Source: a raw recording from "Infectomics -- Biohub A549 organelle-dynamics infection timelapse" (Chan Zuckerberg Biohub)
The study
Live A549 human lung adenocarcinoma cells carrying a fluorescent organelle reporter and a viral-infection sensor are imaged over time on a combined label-free and light-sheet microscope, uninfected or infected with Zika or dengue virus.

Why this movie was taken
It is one of 12 dengue fields (MOI 5, wells C2 and C4) in a systematic collection, not chosen for an event; uninfected and Zika fields were filmed with the same marker. Top panel: fluorescence, green = G3BP1 (cytosolic; gathers in stress granules), magenta = mCherry viral-infection sensor. From general knowledge, not the record, such sensors are anchored in the endoplasmic reticulum and move into the nucleus once cut by the viral protease. Bottom panel: label-free phase of the same field, one plane. 22 frames, 27.8 min apart, from 5 to 14.73 h after infection (taking the archive's time as the first frame); 0.190 µm per pixel. Fluorescence is a projection that may not span the cells' whole depth, shown with gamma 0.7 and fixed contrast; the brightest parts can saturate. No bleaching, drift or focus correction. Fields of one well may overlap.

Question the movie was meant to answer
Over these hours of dengue exposure, do the distributions of G3BP1 and the sensor, or the cells' appearance, change, and if so when and in which cells?

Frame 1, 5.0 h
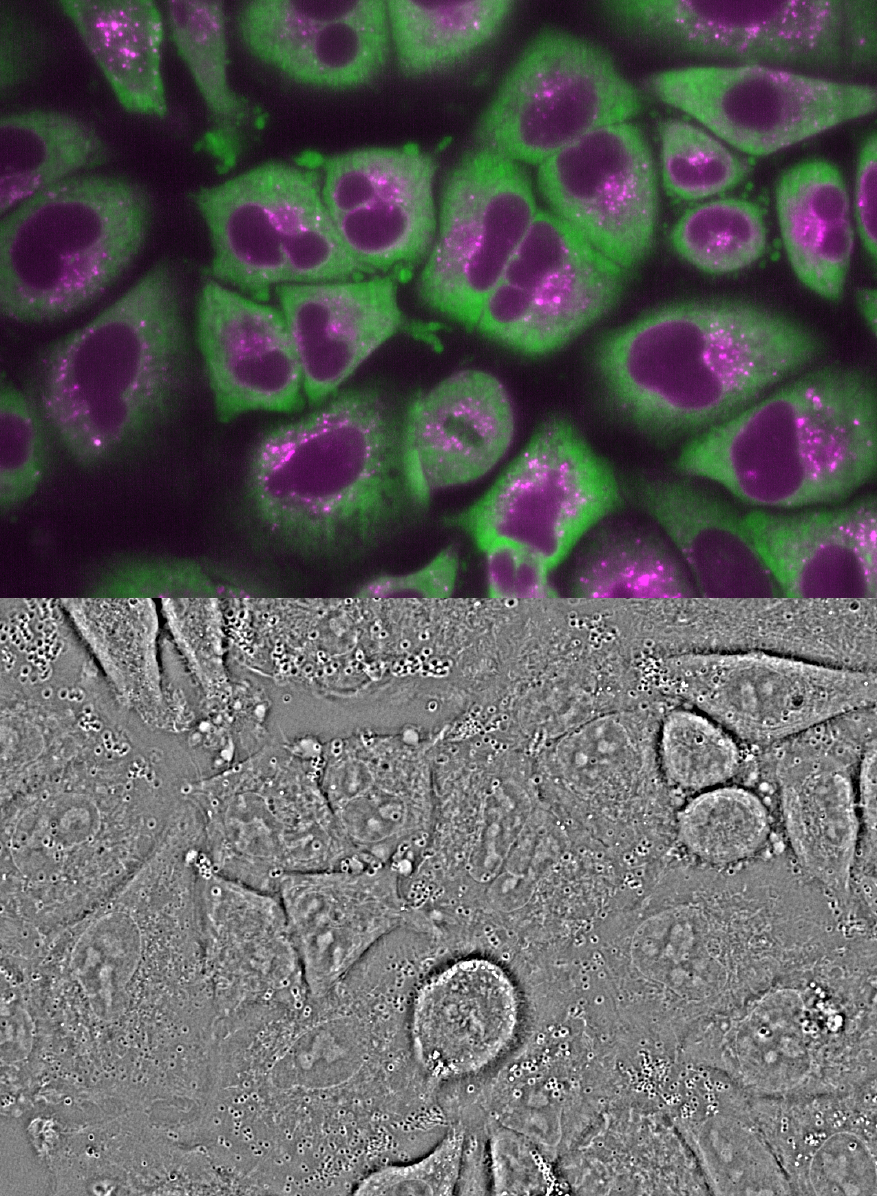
These A549 lung epithelial cells carry two reporters that could register different steps of dengue infection. G3BP1 is a cytosolic RNA-binding protein that condenses with stalled mRNAs into stress granules when translation initiation is blocked, although in other work flaviviruses often suppress that response. Dengue translates its polyprotein at the ER, where the NS2B-NS3 protease processes it. If the sensor works as such sensors usually do, that protease would cut it from its ER anchor and send mCherry into the nucleus.

At 5 h the cells look unstressed. G3BP1 is spread smoothly through the cytoplasm and excluded from interphase nuclei, with no clear stress granules. The sensor sits mostly in clustered puncta beside the nucleus, more like Golgi or endolysosomal compartments than an ER network; some may be mCherry that has resisted degradation. Nearly every nucleus also holds a dim, even sensor signal, so this is probably baseline leakage, and only a later rise would suggest cleavage.

The population is still cycling: one rounded cell excludes both reporters from a central bar, consistent with a metaphase plate, and two small, rounded neighbours are probably recent daughters. Flat, spread cells with intact nuclei and nucleoli in phase show no obvious cytopathic damage. This frame cannot tell which cells are infected.

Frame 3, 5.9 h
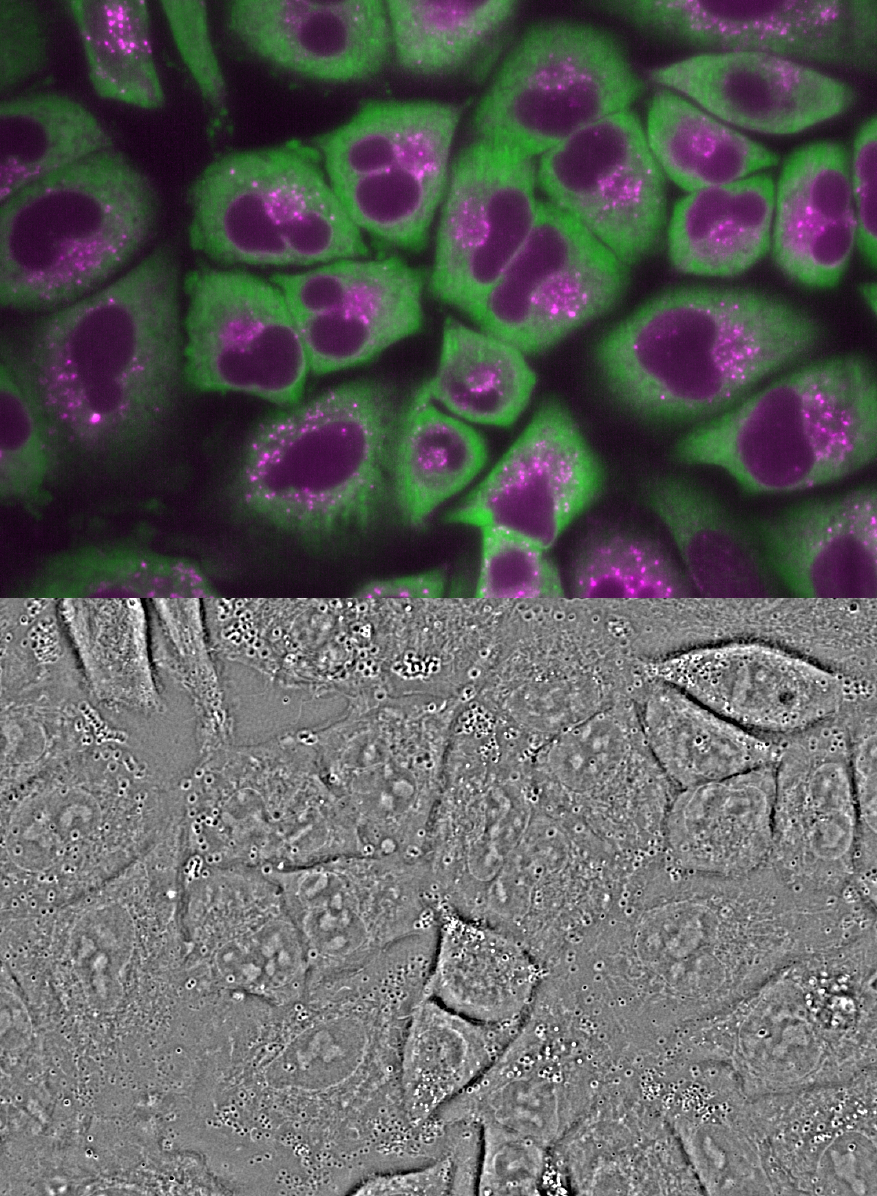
The metaphase cell finishes dividing, so at least this cell completes mitosis despite virus exposure. By 5.5 h it has become two rounded daughters, and by 5.9 h both have flattened, regained angular edges and rebuilt small interphase nuclei that exclude G3BP1. Sensor puncta, spread around the metaphase plate before, go to both daughters and gather at the centre of each new nucleus, which curves around them as a ring or crescent. That fits Golgi or endolysosomal membranes being drawn back toward the centrosome along microtubules while the chromosomes re-form a nucleus around them, though no marker here identifies them. The earlier rounded pair also spreads and presses against its neighbours, supporting the reading that they were recent daughters.

Small G3BP1-containing blebs along several cell margins largely disappear as those cells spread. They were probably transient cytoplasmic protrusions, perhaps from division or handling, rather than early death.

G3BP1 stays diffuse, and no nucleus clearly gains sensor signal above its dim baseline. There is still no visible sign of protease activity or stress granules, which does not exclude early infection.

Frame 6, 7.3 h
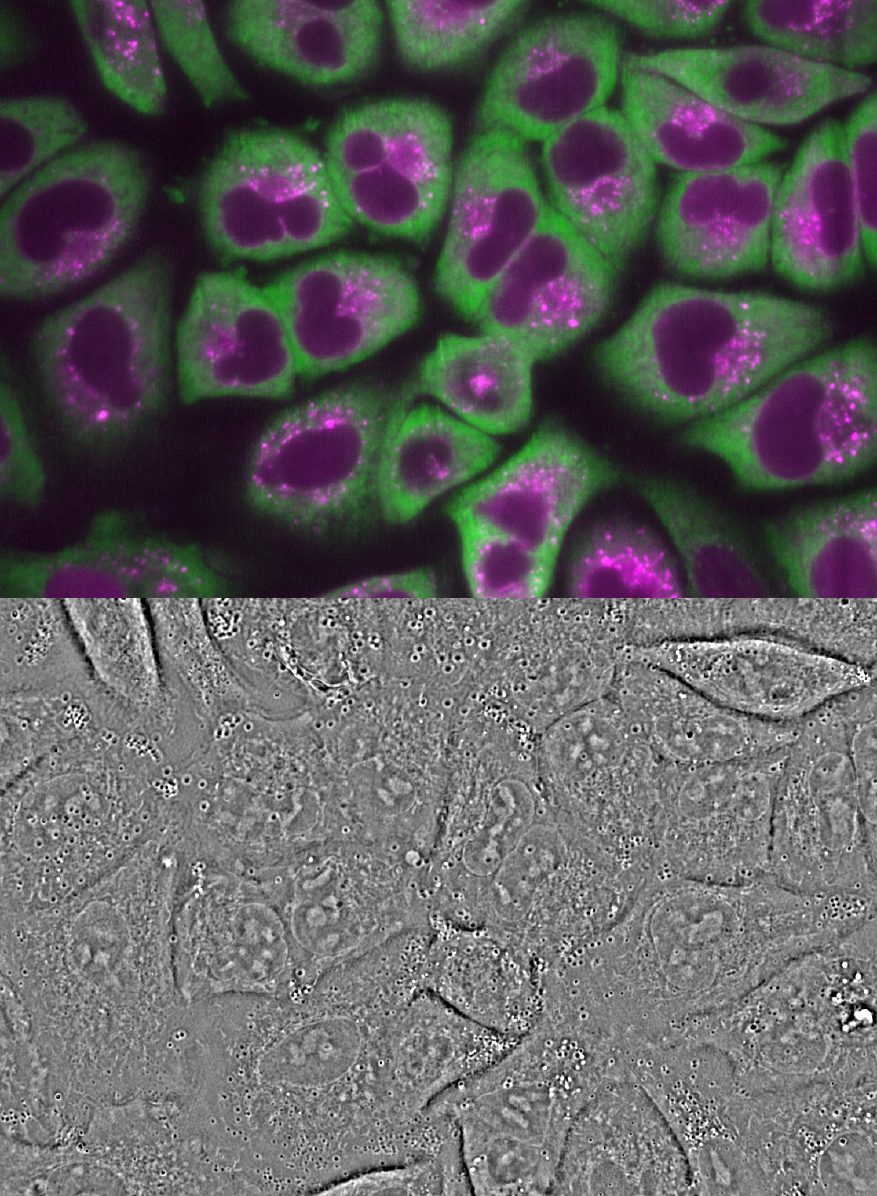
The young post-mitotic cells are settling into interphase, and virus exposure has had no clear effect on that so far. In the pair near the upper edge of the sheet, the daughters flatten, losing their dark phase borders, while their nuclei enlarge, probably as they import protein and decondense chromatin. In the upper daughter the sensor cluster, first encircled by the nucleus, ends up beside a broad oval one. The central pair lags: its phase borders persist in part, and puncta still sit over or within the centre of ring-like nuclei.

Many older cells keep sensor clusters in the notch of a lobed nucleus, a shape already present at 5 h and so not evidence of infection. Neighbours in the left group pull apart and round their outlines, consistent with ordinary motility.

G3BP1 remains diffuse. The first possible sensor response appears at the lower-right corner: a nucleus dimmer than most at 5.9 h roughly doubles its diffuse mCherry by 7.3 h, while typical nuclei hold steady. That could be early protease cleavage, but the cell is cropped and the rise is still small. A second nucleus, at the lower-left edge, is also a little brighter than most, though it has only just come into view.

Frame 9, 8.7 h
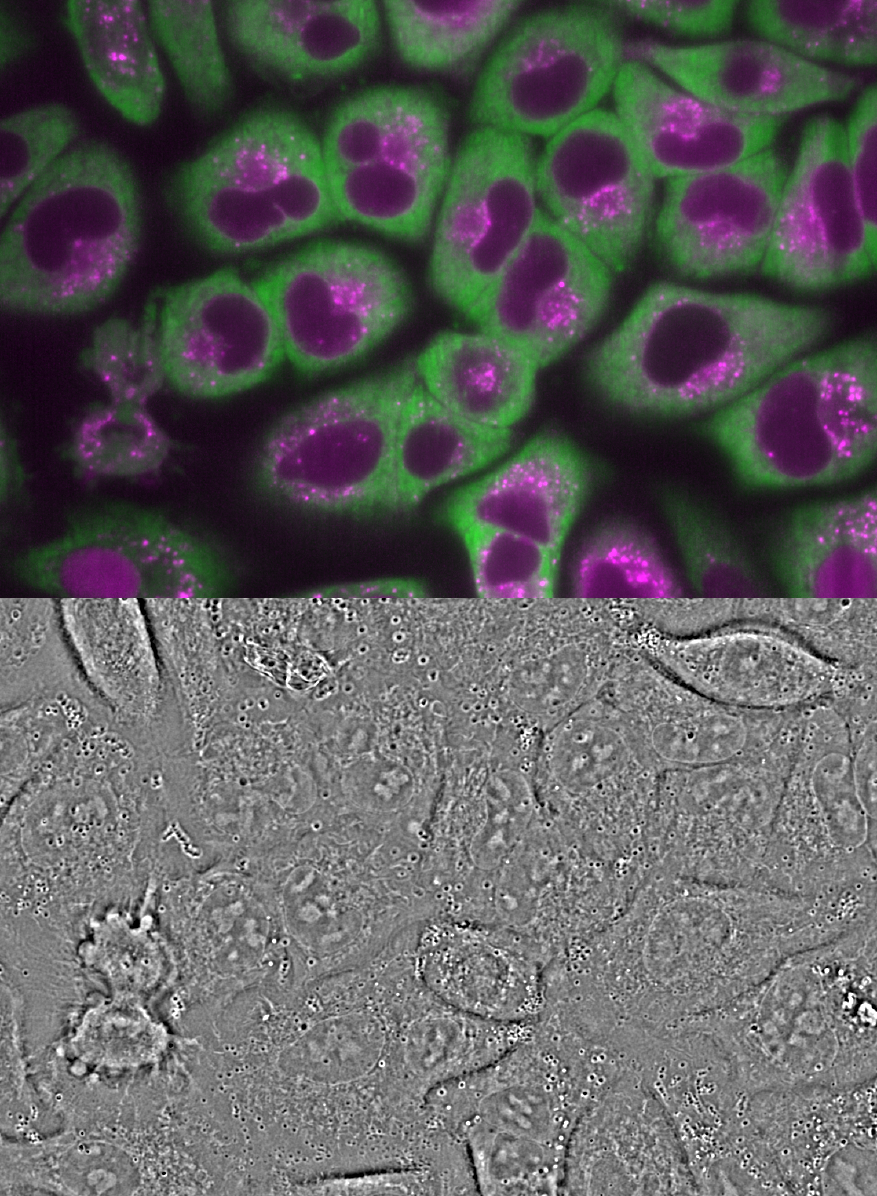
A cell at the upper edge briefly condenses G3BP1, the first candidate stress granules here. Its cytoplasm is smooth at 7.3 h, carries many small bright foci around the nucleus at 7.8 and 8.2 h, and is nearly smooth again by 8.7 h, so the condensates last only about half an hour to an hour. Quick dissolution fits a passing stall in translation better than a fixed aggregate. Its nucleus stays dark, so nothing ties this to viral protease.

Another cell, at the left of the group, enters mitosis. Its nucleus is intact at 7.8 h. By 8.2 h the nuclear envelope has evidently broken down: G3BP1 fills the former nucleus around dark, probably chromosomal, patches. By 8.7 h it is two blebbing lobes joined at a narrow waist, with sensor puncta in both. Blebbing is common as cortical actomyosin contracts during cytokinesis; apoptosis is less likely, but respreading would settle it.

In the lower daughter of the central pair, puncta move to the side of a rounder nucleus, while its sister keeps them central.

Two nuclei at the lower corners keep gaining mCherry: the right one is about half again as bright as at 7.3 h and the left one rises more slowly. Steady increase in undivided cells favours cleavage over fixed high expression.

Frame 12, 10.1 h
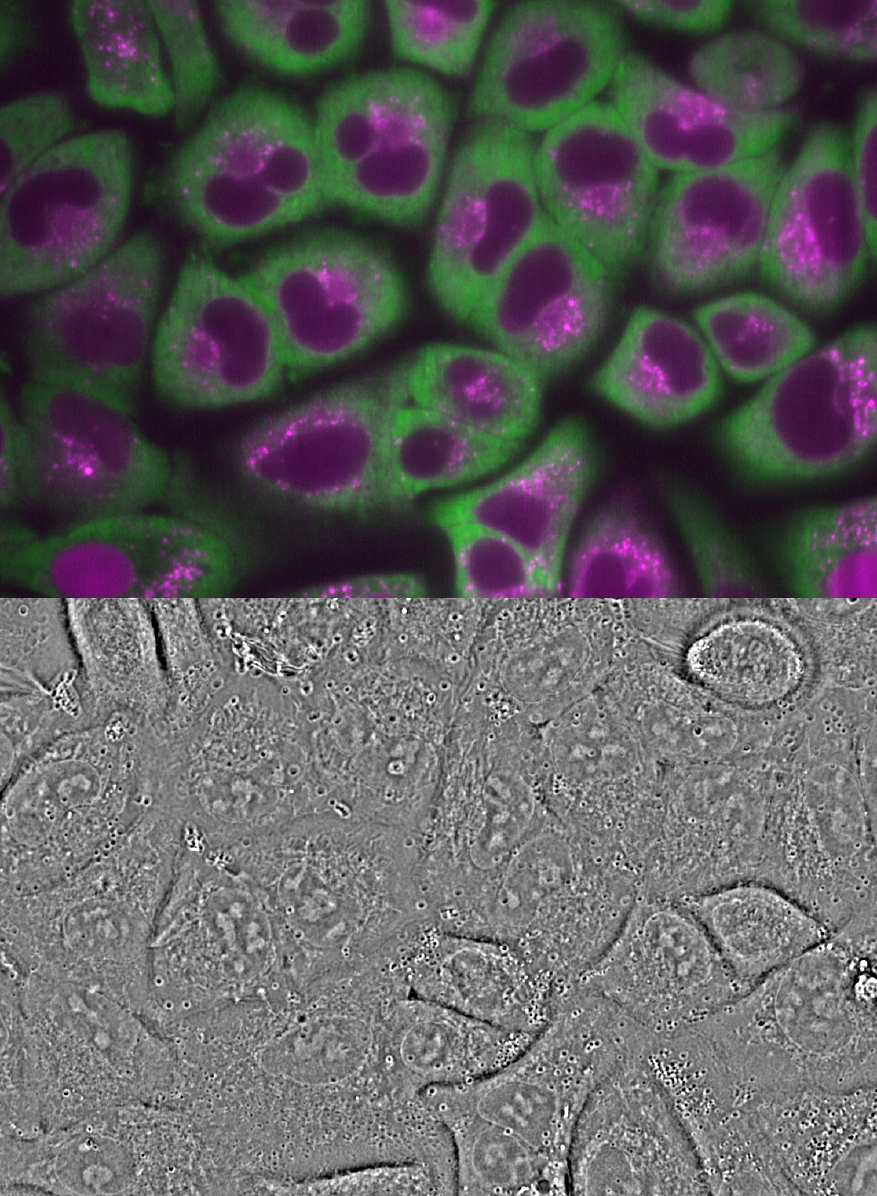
The left dividing cell has completed cytokinesis: its two blebbing lobes respread by 9.2 h as daughters with G3BP1-excluding nuclei and flatten further by 10.1 h, which rules out the apoptosis I left open.

A second cell, right of the central pair, divides quickly. Its nucleus is intact at 8.7 h; at 9.2 h it is round, with a chromosome plate in phase and sensor puncta excluded from the spindle region; by 9.6 h it is two daughters. Puncta again lie within the new nuclei at first, then shift to one side in the left daughter, supporting re-formation around a central membrane cluster. By 10.1 h that daughter's nucleus holds about as much dim mCherry as the mother's did at 7.8 h, so division alone need not fill a nucleus with sensor. A cell cut by the upper edge also rounds at 9.2 h and respreads by 10.1 h, probably another division. The spindle-shaped cell at upper right rounds up and loses its G3BP1-free nucleus, so it is probably entering mitosis.

G3BP1 stays diffuse. The lower-right nucleus keeps brightening and now holds about four times its 5.9 h mCherry without having divided, the best candidate for viral cleavage so far. The lower-left nucleus has almost levelled off.

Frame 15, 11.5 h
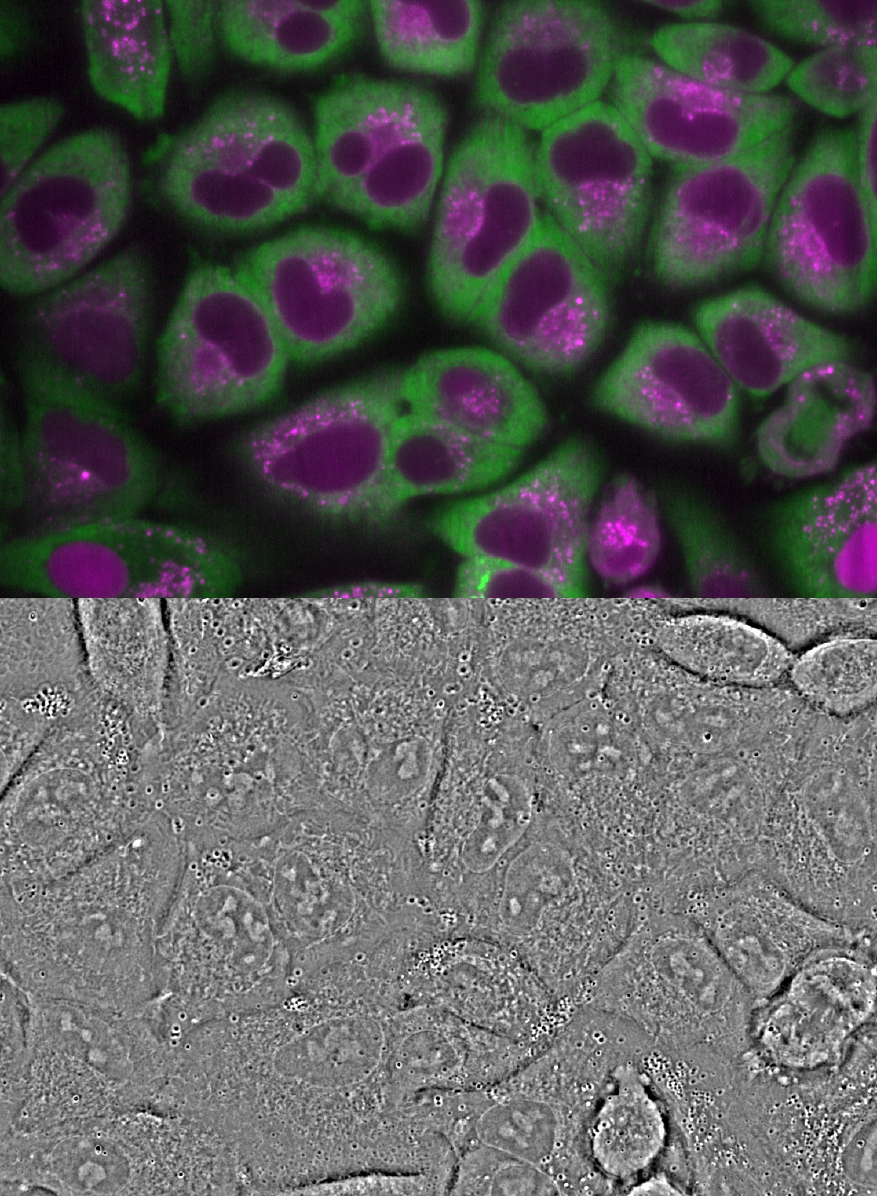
One cell at the lower edge, next to a flat neighbour, forms G3BP1 condensates, more strongly than the brief foci seen earlier at the upper edge. Its G3BP1 is smooth at 10.6 h, breaks into small foci at 11.0 h, and by 11.5 h sits in fewer, larger clumps beside the nucleus, as if the foci had fused. Stalled translation would explain this, but this cell is among the brighter G3BP1 expressers, and overexpressed G3BP1 can condense on its own. Its visible nucleus gains no sensor, so nothing ties the condensates to viral protease.

Division continues. The upper-right cell splits by 10.6 h, confirming mitosis, and its daughters respread. A sensor-rich lower-edge cell rounds up and divides between 11.0 and 11.5 h. The large cell at the right loses its nuclear envelope by 11.0 h; by 11.5 h it is blebbing, with G3BP1 in a central zone free of sensor puncta, probably an anaphase spindle region.

The lower-right nucleus gains nearly half again as much mCherry over this interval, and its cytoplasm now holds much less diffuse mCherry relative to G3BP1 than at 8.7 h. Loss outside with gain inside is what release from the ER and nuclear import would produce. The lower-left nucleus stays bright but flat; no other nucleus clearly joins them.

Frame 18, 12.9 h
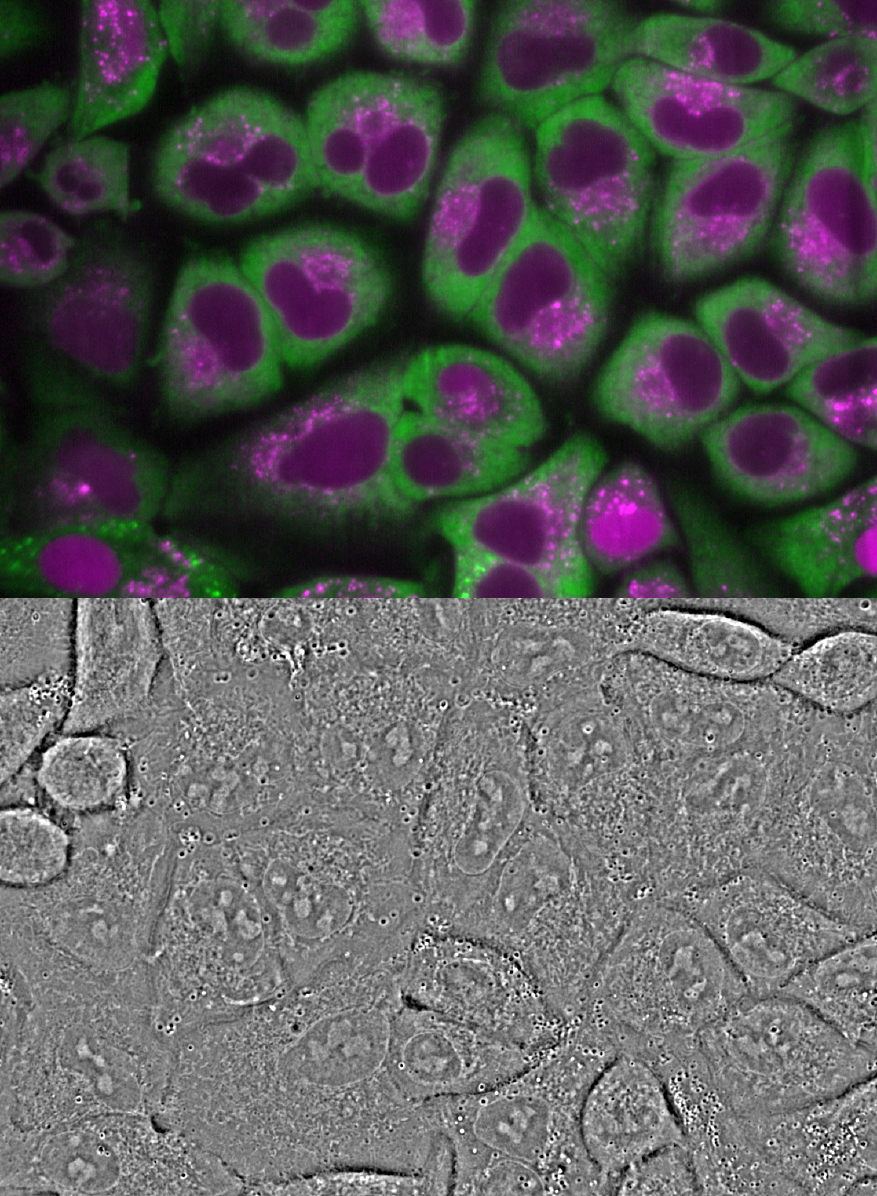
Another cell now condenses G3BP1. The lower-left cell, with its sensor-rich nucleus, is smooth at 12.4 h and full of scattered foci by 12.9 h, consistent with stress granules forming within half an hour. Its G3BP1 is not especially bright, so overexpression is a weaker explanation here. It is the first cell pairing condensates with high nuclear mCherry, which suggests infection; but that nucleus was bright hours earlier, so the link is unproven. In the lower-edge cell the large clumps of 11.5-11.9 h break into several smaller foci that are still bright at 12.9 h: the condensate rearranges but has not dissolved after nearly two hours.

The sensor-rich daughter at the lower edge fills its nucleus with mCherry from 11.9 h, intensifying to 12.9 h. Cleavage is plausible, but post-mitotic import of mCherry already free in its bright mother would look similar. The upper daughter of the central pair, undivided since 5.5 h, also starts a slow nuclear rise that clearly exceeds its sister's.

The large right cell completes division, its upper daughter receiving more bright puncta, and the far-left cell rounds up and divides by 12.9 h. Most other cells are unchanged.

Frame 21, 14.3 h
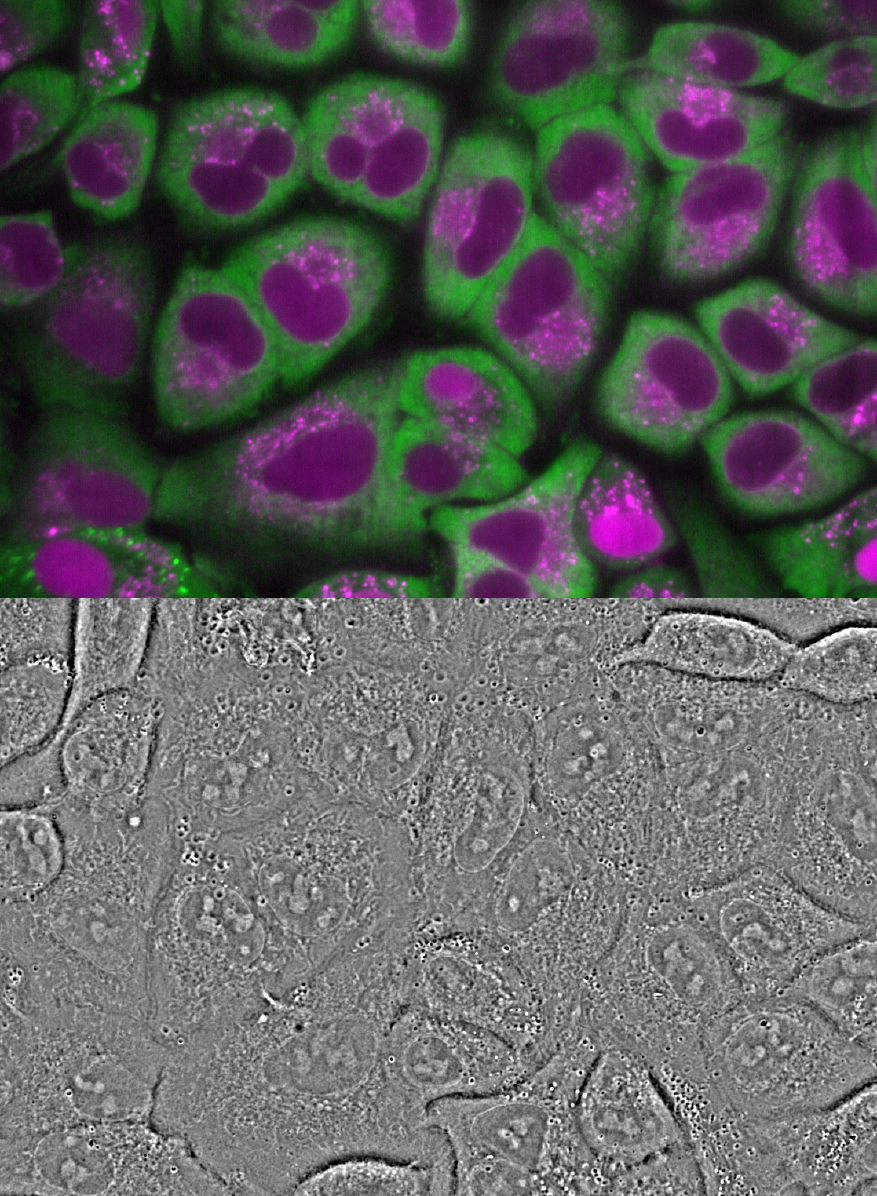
The upper daughter of the central pair now gives a strong, uncropped case for viral cleavage of the sensor. Its nucleus brightens stepwise to more than twice its 11.5 h level, while the adjoining sister remains much dimmer. This cell divided near 5.5 h, so mixing at mitosis cannot easily explain such a late rise, and focus drift should affect both sisters. In another ER-anchored dengue reporter, nuclear signal began near 8 h and reached half its maximum near 14 h (PMC9640912), so this timing is reasonable. A thicker, more compact nucleus or another source of free mCherry remains possible. Its G3BP1 stays diffuse, so cleavage, if real, need not come with stress granules.

The lower-right nucleus and the lower-edge daughter also keep climbing; a rise still continuing nearly three hours after division is hard to explain by post-mitotic import alone. Many other nuclei brighten slightly together, a shared drift that could include focus.

The lower-left cell keeps its G3BP1 foci for about 1.4 h, suggesting sustained rather than brief stress, and its nucleus brightens further. The lower-edge condensing cell loses its foci between 13.3 and 14.3 h, so that condensate is reversible.

The far-left daughters respread and enlarge their nuclei. Most other cells keep diffuse G3BP1 and intact morphology.

